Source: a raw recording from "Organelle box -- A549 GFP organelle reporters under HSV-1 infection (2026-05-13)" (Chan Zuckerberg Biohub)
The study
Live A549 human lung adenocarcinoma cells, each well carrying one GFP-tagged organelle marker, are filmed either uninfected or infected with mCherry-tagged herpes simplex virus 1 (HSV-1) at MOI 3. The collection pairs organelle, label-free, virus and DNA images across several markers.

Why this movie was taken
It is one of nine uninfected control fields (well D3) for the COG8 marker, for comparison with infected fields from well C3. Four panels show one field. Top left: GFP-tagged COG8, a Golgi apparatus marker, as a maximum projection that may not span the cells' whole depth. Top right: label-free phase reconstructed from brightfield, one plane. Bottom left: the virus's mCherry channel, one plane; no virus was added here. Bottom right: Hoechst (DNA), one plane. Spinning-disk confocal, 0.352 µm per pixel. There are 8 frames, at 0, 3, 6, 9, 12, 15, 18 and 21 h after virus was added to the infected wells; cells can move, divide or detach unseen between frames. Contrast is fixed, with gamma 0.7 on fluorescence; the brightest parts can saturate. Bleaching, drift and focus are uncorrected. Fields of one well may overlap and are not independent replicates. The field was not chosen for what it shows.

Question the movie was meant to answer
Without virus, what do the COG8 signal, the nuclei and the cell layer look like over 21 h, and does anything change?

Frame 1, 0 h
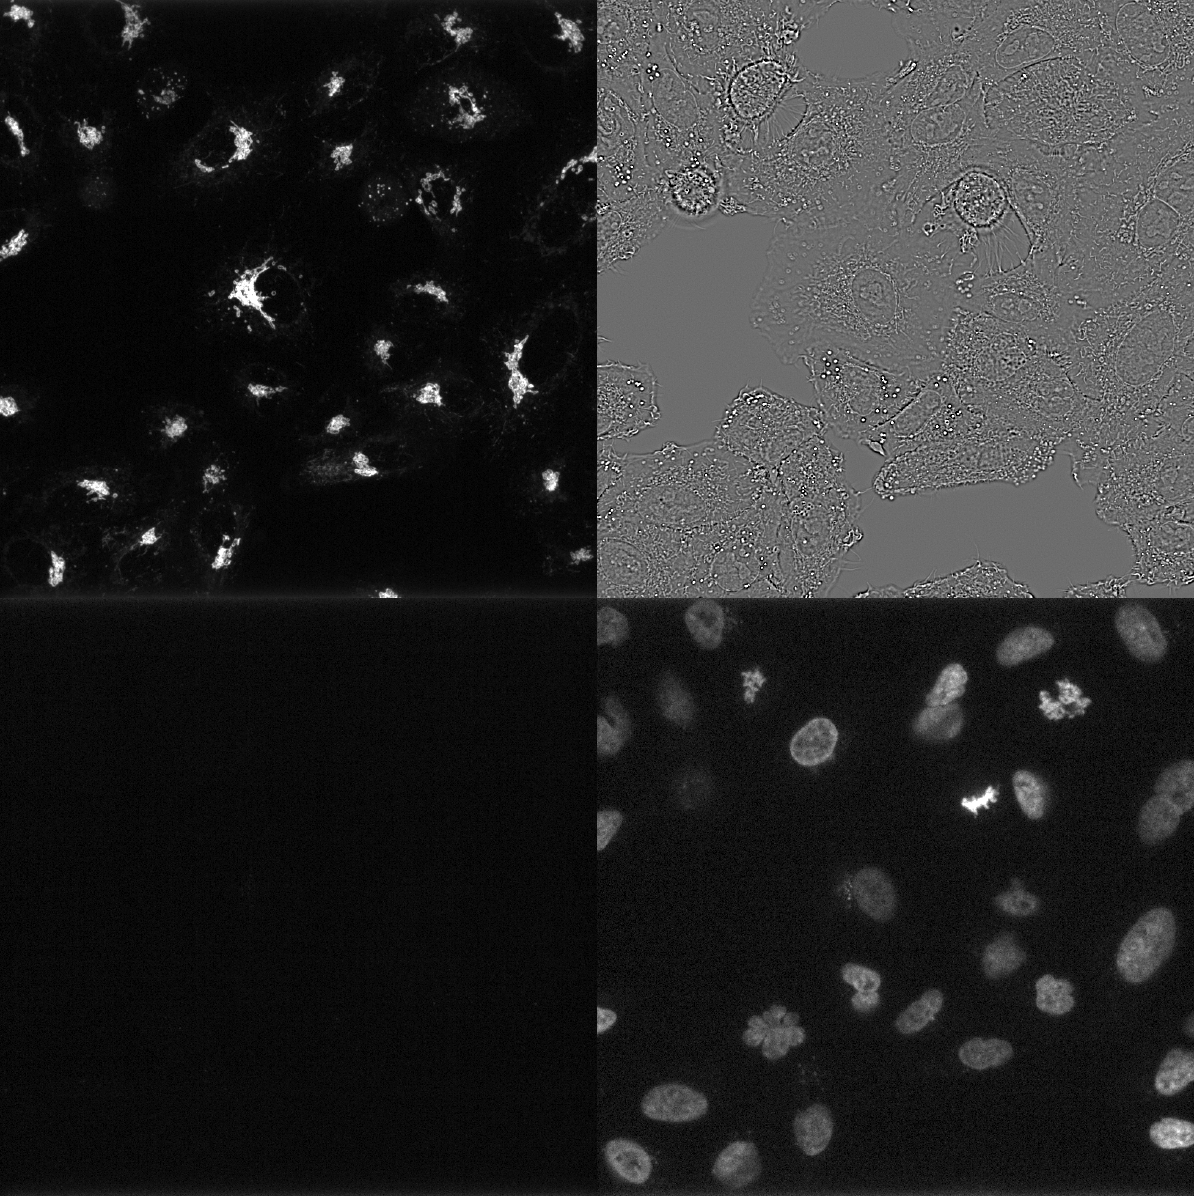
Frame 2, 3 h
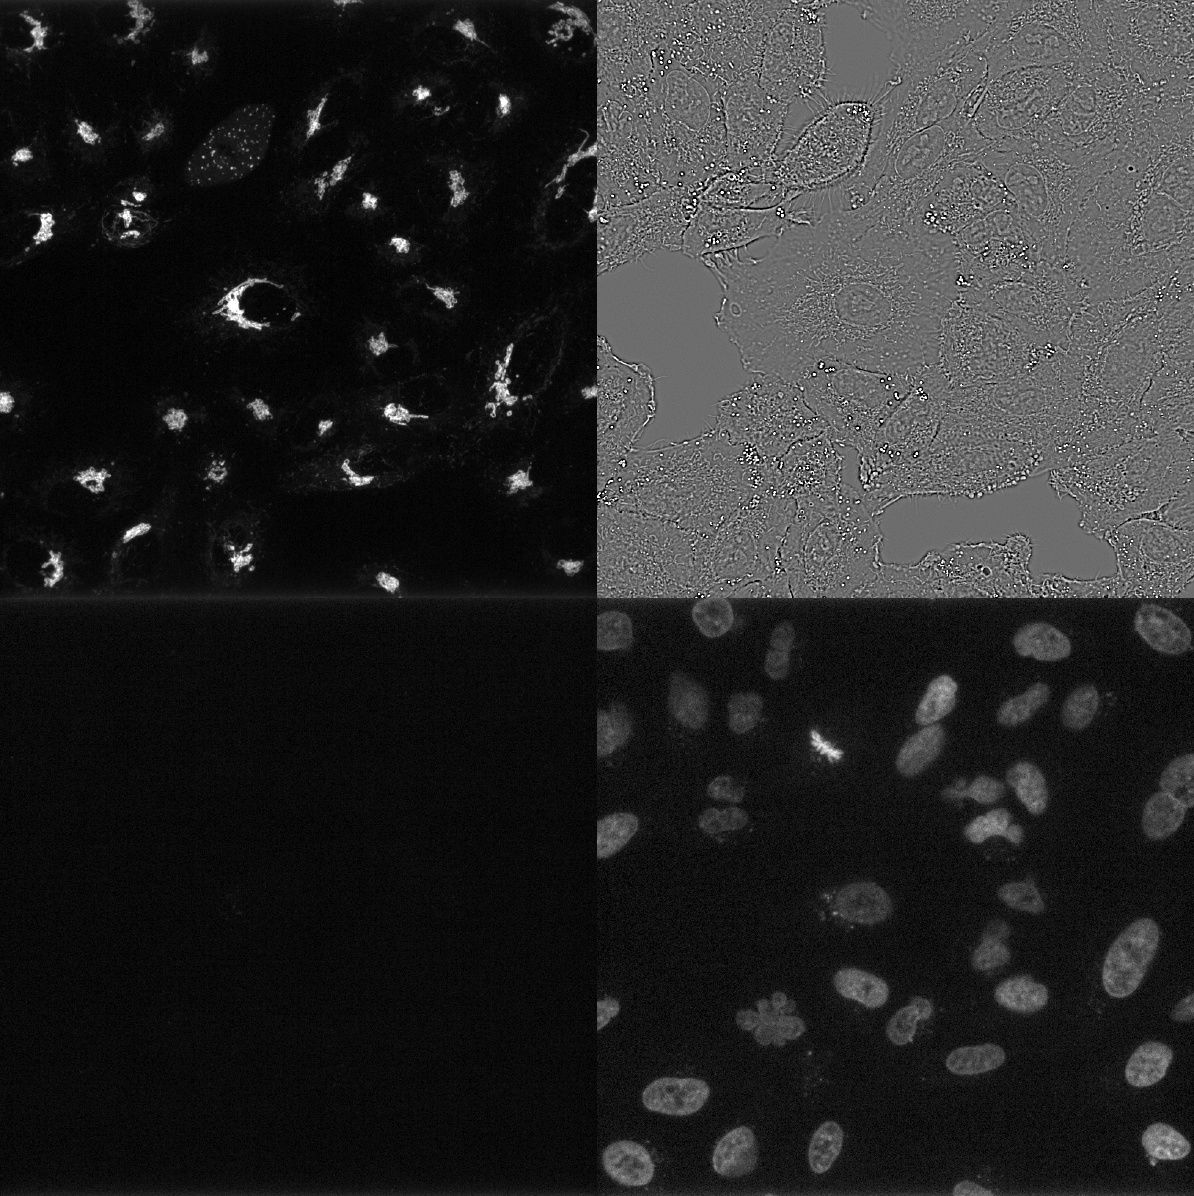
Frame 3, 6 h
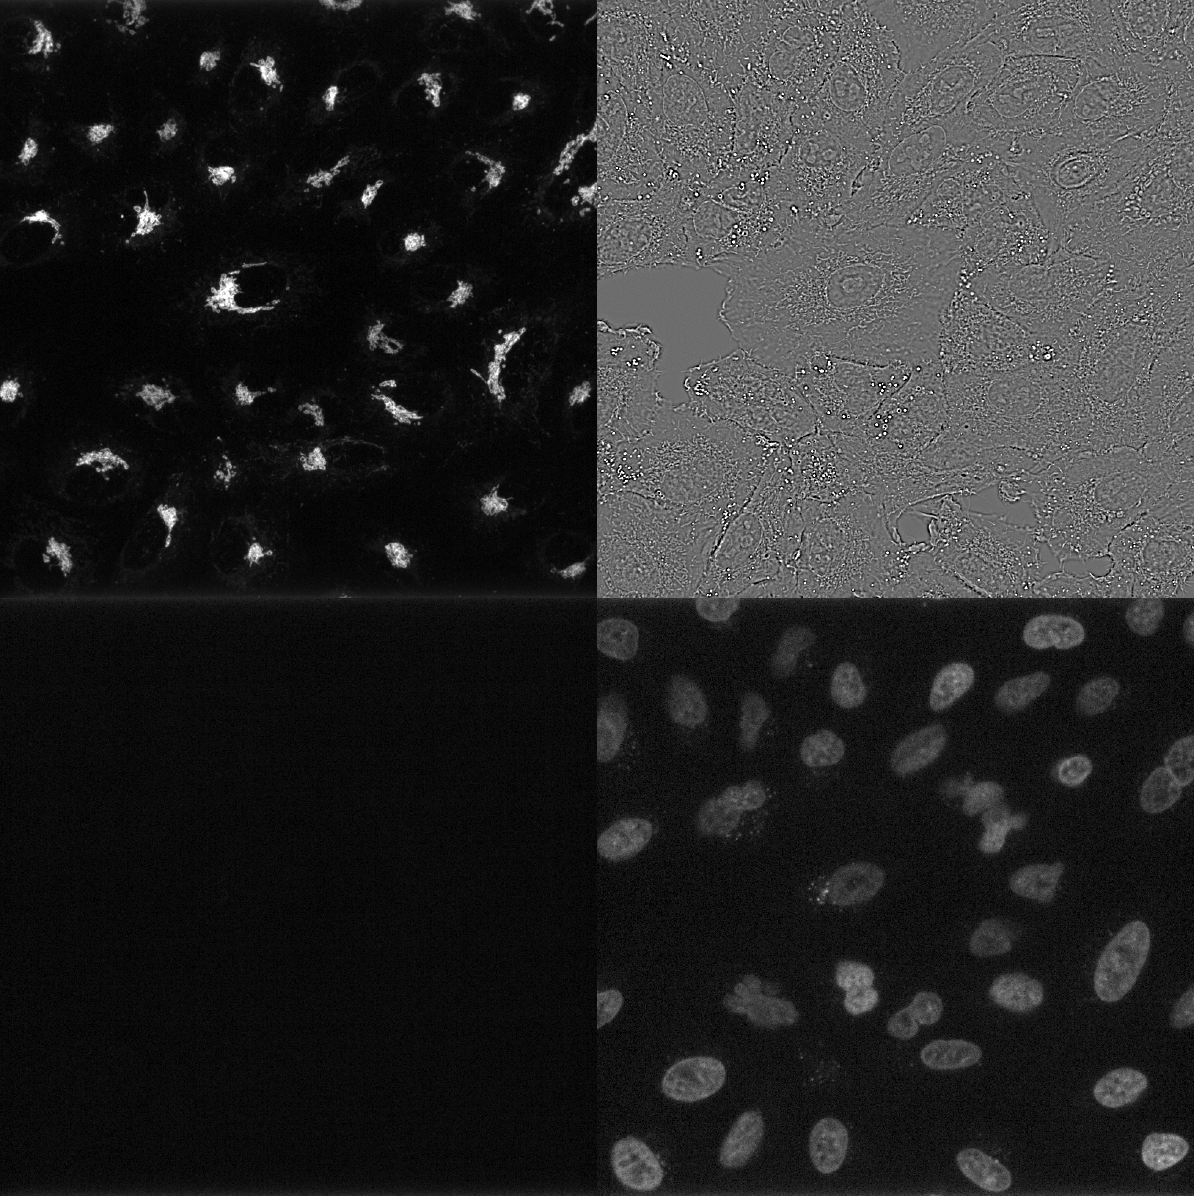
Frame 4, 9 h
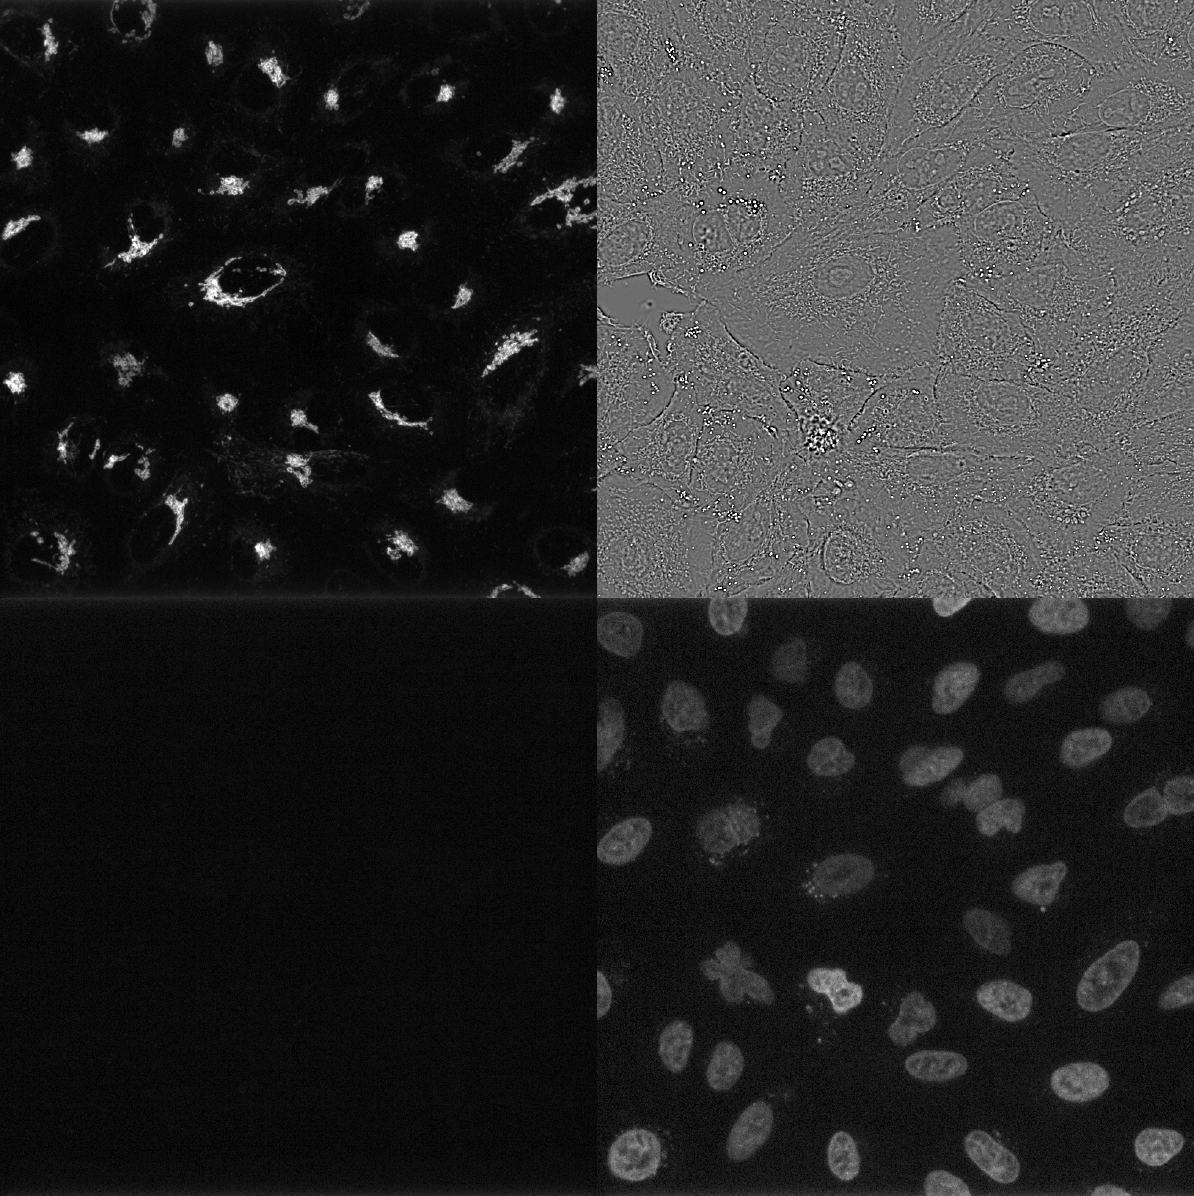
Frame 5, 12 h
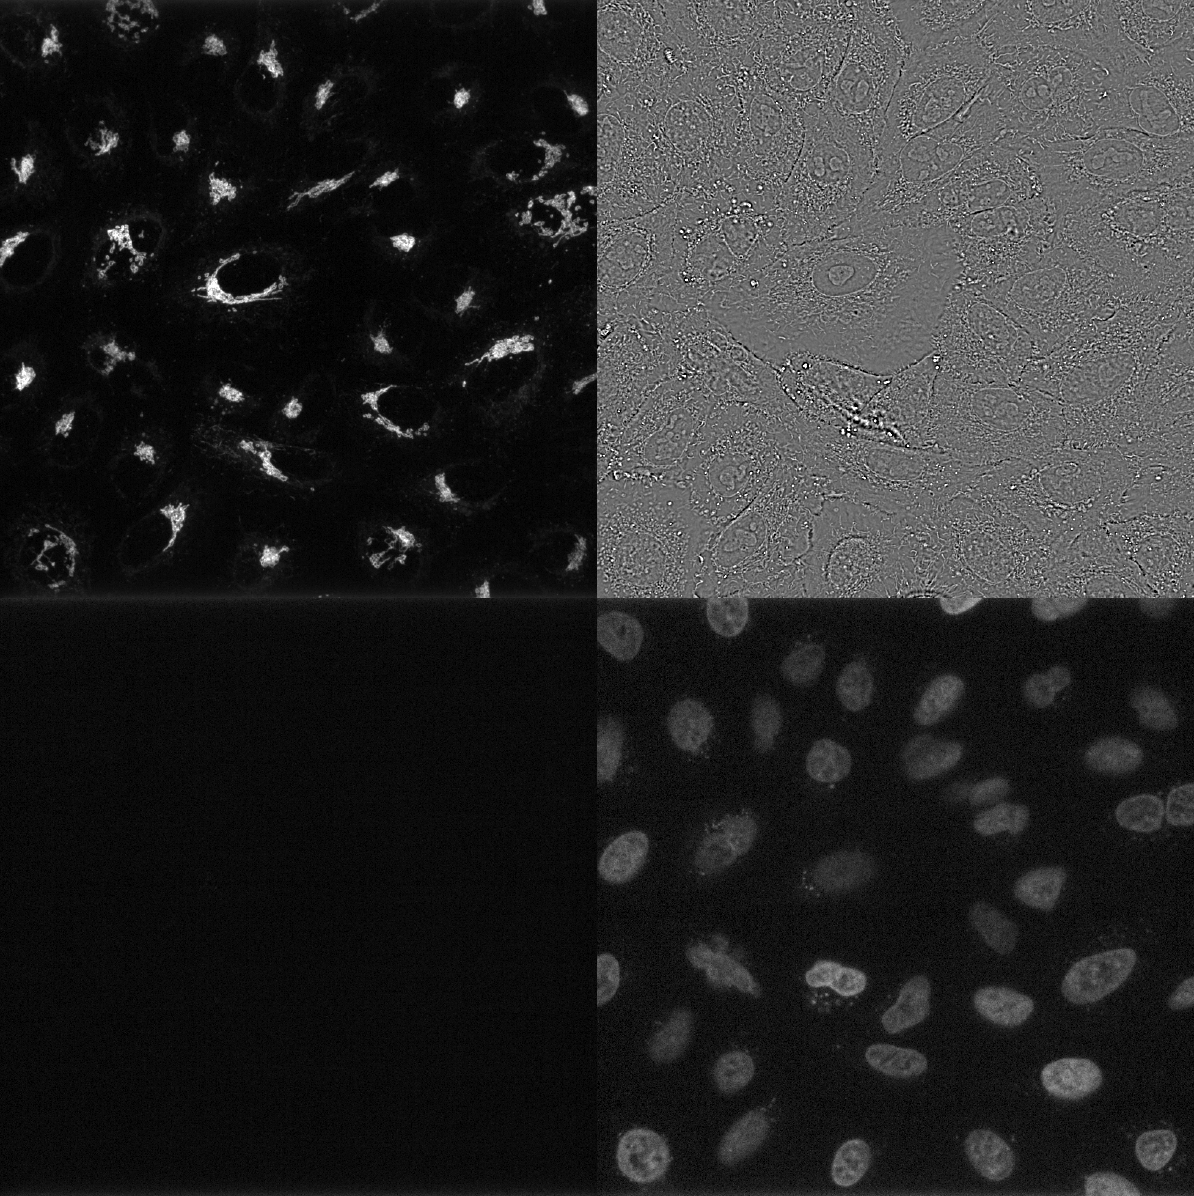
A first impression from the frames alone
Initially compact Golgis convert one after another into long perinuclear arcs in cells that are not seen to divide. Frames: in both cells COG8 starts as a compact cluster or short ribbon. In the right-hand cell it becomes an arc by 9-12 h and an almost closed ring by 15-18 h. In the other it lengthens by 12-15 h and curves round an oval nucleus by 18-21 h. Each appears to keep one large nucleus while many neighbours divide. The notes treat the curved Golgi as a standing feature of large cells; the contact sheets suggest a one-way transition, so such cells become commoner. Established: Golgi ribbons can extend round the nucleus in large, senescent or polyploid cells, and DNA damage can spread the Golgi. Inference: some cells may be leaving the cycle, possibly because of Hoechst plus light; normal spreading or a long G2 could also explain it. This matters because it is a virus-free, slow change in Golgi shape that could be mistaken for an infection effect.

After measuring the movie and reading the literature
Some Golgis wrap the nucleus; such cells can divide
In uninfected lung cancer cells a few compact Golgi bodies stretch into an arc around the nucleus over 12–21 hours, but cells with such arcs were not seen to divide less often than others, so the shape is not evidence of leaving the cell cycle, and its cause was not tested.

What is seen. First, the limits: no phase marker, damage marker or dye-free control exists here, so cause is untested. Two uninfected A549 cells each keep one nucleus through eight frames while the COG8-labelled Golgi lengthens beside it. In the right-hand cell it borders 22% of the nuclear outline at 0 h, 58% at 12 h and 72–75% at 18–21 h, while nuclear area grows from 164 to 294 µm². This survives a relative threshold and removal of Golgi projected over the nucleus (19% to 67%). The left-hand cell is weaker: 28% to 53%, but 28% to 33% once overlying Golgi is removed, so the maximum projection may have made much of its final arc. Seven of 50 initially compact tracks in four fields of one well rose steadily, three of them doubtful. Arc cells did not become commoner, and some arcs shortened. The observation is partly confirmed.

What it means. The first reader suggested that such cells may be leaving the cycle. That is not supported: 5 of 47 cells that ever had an arc, and 7 of 172 that never did, were caught dividing (p=0.14). Six of 14 traced mothers had an arc in the frame before division, and one in field D2 wrapped its nucleus steadily from 3 to 15 h and was in metaphase at 18 h. An apparent enrichment of arcs before division is significant per cell-frame (p=0.011) but not per cell and not at every cut-off, so I do not claim it. Whether the two named cells themselves would have divided is unknown.

PMC7290758, which I opened, reports that RPE1 Golgis are compact in G1, spread along the nuclear envelope in S and largely encircle the nucleus in G2. The right-hand cell fits that well, and I hold it the leading cause for that cell at about 45%. As a rule for these A549 cells it did poorly: of eight mothers followed for 12 h or more, one rose before division and six stayed below 40%; 36 candidate newborns showed no gain with age; gain did not follow nuclear growth. Size or spreading is the main rival, since coverage is highest over the largest nuclei. Arrest under Hoechst and light remains possible for individual cells.

The record has no paper. What remains is an A549/COG8 example of a known kind of Golgi change and a control warning, inferred: a Golgi wrapped round the nucleus is not by itself a sign of infection or of cycle exit.

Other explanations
(1) Cell spreading, size, crowding or polyploidy, about 30%: median coverage is 0.33 for nuclei 260–300 µm² and 0.47 above 300 µm² against 0.25–0.28 below; the central cell keeps an arc for 21 h. Against: across tracks, gain is unrelated to nuclear growth, and the right-edge cell (about 380 µm²) has no long arc. Cell area was not measured. (2) Arrest or slow G2 after Hoechst plus light, about 12%: R, L, the central cell and D4 track 9 are not seen to divide by 21 h. Against: no deficit of divisions among arc cells and no accumulation of arcs. The needed dye-free, low-exposure and p21/gamma-H2AX/EdU tests cannot be run here. (3) DNA-damage Golgi dispersal through GOLPH3, about 5%: the reviewed response is extension, then fragmentation and dispersal; R stays a largely continuous ribbon. (4) Artefact, under 5% for R, about 40% for the size of L's change: L depends on Golgi projected over the nucleus. Display saturation (8% of R's and 5% of L's Golgi pixels at 0 h, falling) is too small to explain R.

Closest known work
PMC7290758 (opened): RPE1 cells, 3D live imaging, BrdU/EdU and FUCCI. Golgi compact in G1, spreading along the nuclear envelope in S, largely encircling it in G2, recompacting shortly before division; measured as percent of nuclear perimeter close to Golgi. Same: a compact ribbon becoming a perinuclear arc in a single live cell, and arcs in some cells before division. Differs: A549 and COG8, 3 h frames, maximum projection, no phase marker; and here most mothers and newborns did not follow the sequence. PMC4595774 (opened): DNA damage extends, fragments and disperses the Golgi; no damage marker here. PMC5962532 and PMC10509460 (not opened; openings seen): SiR-Hoechst, a related dye, causes DNA damage and G2 arrest or mitotic errors. What is left as new: only the A549/COG8 instance and the hint that most A549 cells reach mitosis without wrapping.

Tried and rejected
Arc enrichment before division: significant by cell-frame (5 of 82 arc versus 7 of 561 compact non-edge frames, p=0.011; nuclei >=200 µm², p=0.041; 210–280 µm², p=0.064) and with one random frame per non-dividing cell (median p=0.024), but not per cell (p=0.14; tracks of two or more frames, 3 of 32 versus 6 of 101, p=0.45; median coverage, p=0.058), not at cut-offs 0.35, 0.40 or 0.60 (p=0.06, 0.15, 0.20), and not for the relative threshold in large nuclei (p=0.067) or for the rank test on coverage (p=0.074). I therefore do not claim enrichment. Newborn coverage rising with age: no (newborns were inferred from track start and nuclear size, so some are tracking losses). One-way change: 35 upward and 27 downward crossings of 0.45; single-step jumps above 0.25, 10 up and 11 down; sustained track trends 7 up, 2 down. Integrated Hoechst: flat in R, up 1.8-fold in L, unusable for ploidy because single-plane, with bleaching and focus uncorrected. Infected fields C3_5 and C3_11: relative-threshold arc share 0.33 and 0.53 at 21 h, with 9 and 15 measurable nuclei, but the fixed-threshold median coverage stayed 0.31 and 0.25; not inspected by eye. Divisions were picked by eye from a noisy detector and may be incomplete.

